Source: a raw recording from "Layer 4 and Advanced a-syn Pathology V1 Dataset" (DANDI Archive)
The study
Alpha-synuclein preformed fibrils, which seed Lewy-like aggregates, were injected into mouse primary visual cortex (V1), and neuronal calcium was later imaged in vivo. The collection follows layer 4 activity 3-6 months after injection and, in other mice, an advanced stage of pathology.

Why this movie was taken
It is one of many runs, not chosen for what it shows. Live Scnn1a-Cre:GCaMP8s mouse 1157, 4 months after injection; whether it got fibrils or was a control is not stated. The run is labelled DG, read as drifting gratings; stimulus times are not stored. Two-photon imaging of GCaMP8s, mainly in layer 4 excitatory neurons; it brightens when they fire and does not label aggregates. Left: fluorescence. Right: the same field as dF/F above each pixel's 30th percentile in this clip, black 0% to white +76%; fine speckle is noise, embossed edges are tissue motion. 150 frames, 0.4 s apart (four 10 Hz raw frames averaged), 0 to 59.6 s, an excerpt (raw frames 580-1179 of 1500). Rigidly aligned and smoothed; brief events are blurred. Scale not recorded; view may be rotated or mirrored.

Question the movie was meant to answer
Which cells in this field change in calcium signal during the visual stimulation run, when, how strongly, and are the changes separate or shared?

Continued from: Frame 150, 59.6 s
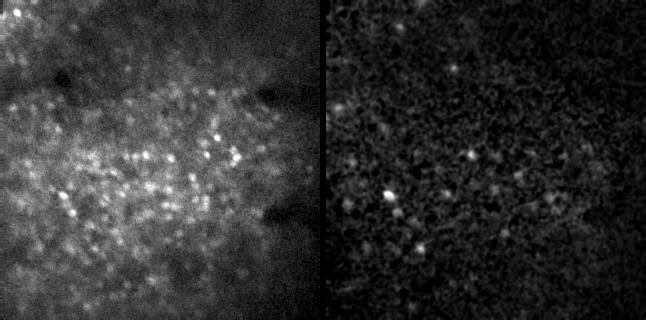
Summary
Scnn1a-Cre neurons, mainly excitatory cells of layer 4, take turns firing in small, changing sets. In V1 generally, such cells relay thalamic visual input, and many prefer particular orientations. Here, GCaMP8s rises report recent spiking. Few cells are active at once in the first ten seconds; one soma dominates at 0 s and probably fires again at 3.6 s. Broader sets follow at about 12-16 and 24-26 s, then activity wanes to a lull near 32 s. Separated neurons reignite it at 32.8-33.2 s, and a local group joins at 37.6 s. The broadest recruitment comes at 44.8-46.4 s, with about 20 of 125 followed somata clearly active, and a second crest at 52-53 s. Touching neurons in the bright cluster are active at about 53.6 s and again at 58.0 s. By 59.6 s, activity is sparse. Sets often rise nearly together but decay separately, and neighbours frequently exchange activity. The field-wide haze also pulses, partly every 4 s, probably neuropil calcium; real tissue motion is clear mainly at 44.0 and 59.2 s. Nothing seen identifies alpha-synuclein pathology.

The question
Partly answered. Individual somata clearly change, from weak rises to near or above +76%, where the display limits comparison. Activity is both separate and shared. The number of active cells fluctuates more than if each cell kept its own independent timing, even after slow trends are removed, with the clearest shared onsets at 37.6, 44.8 and 51.6 s, although the tissue also moves at 44.0 s. Durations are largely individual: 44.4 and 58.4 s show divergence best, and at 51.2 s one of two touching margin somata dominates. Stimulus times are not stored, but the haze carries a 4.0 s rhythm at a matching phase from run start in four grating runs from three mice, and only weakly in two spontaneous runs. That points to a repeating visual stimulus. Single-cell onsets do not clearly follow the rhythm, so which somata respond to gratings, and their tuning, cannot be established.

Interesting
1. Field-wide haze follows a 4 s rhythm, with troughs near multiples of 4 s and peaks about 2 s later, while somata do not clearly follow it. Neuropil pooling many inputs could report the stimulus more reliably than single cells, as found in layer 2/3 (PMC5519560). Confidence is moderate: the rhythm explains only about a sixth of the haze variation, and arousal or brightness could supply the rest. Test with recorded stimulus times and blank trials.

2. Touching neurons exchange activity. Different bright-cluster somata dominate at 20.8 and 37.6 s, and margin neighbours swap by 50.4 s. This could reflect mixed tuning at fine scale. The alternation is fairly certain, the cause is not. Test with neuropil-corrected traces aligned to grating direction.

3. Cells that rise together stay active for different times. The pair raised at 33.2 s separates within two seconds. Continued spiking, inhibition or calcium clearance could set duration. Confidence is moderate. Test with faster imaging plus targeted electrical recording, then compare fibril-injected and control mice with aggregates labelled.

4. One local patch is recruited again. A soma active from 33.2 to about 37.6 s probably dominates again at 59.6 s, and the same lower-edge neighbour is raised both times. A recurring ensemble or shared input is possible. Confidence is low to moderate, given two episodes and motion at 59.2 s. Test for repeats across trials and in darkness against shuffled traces.

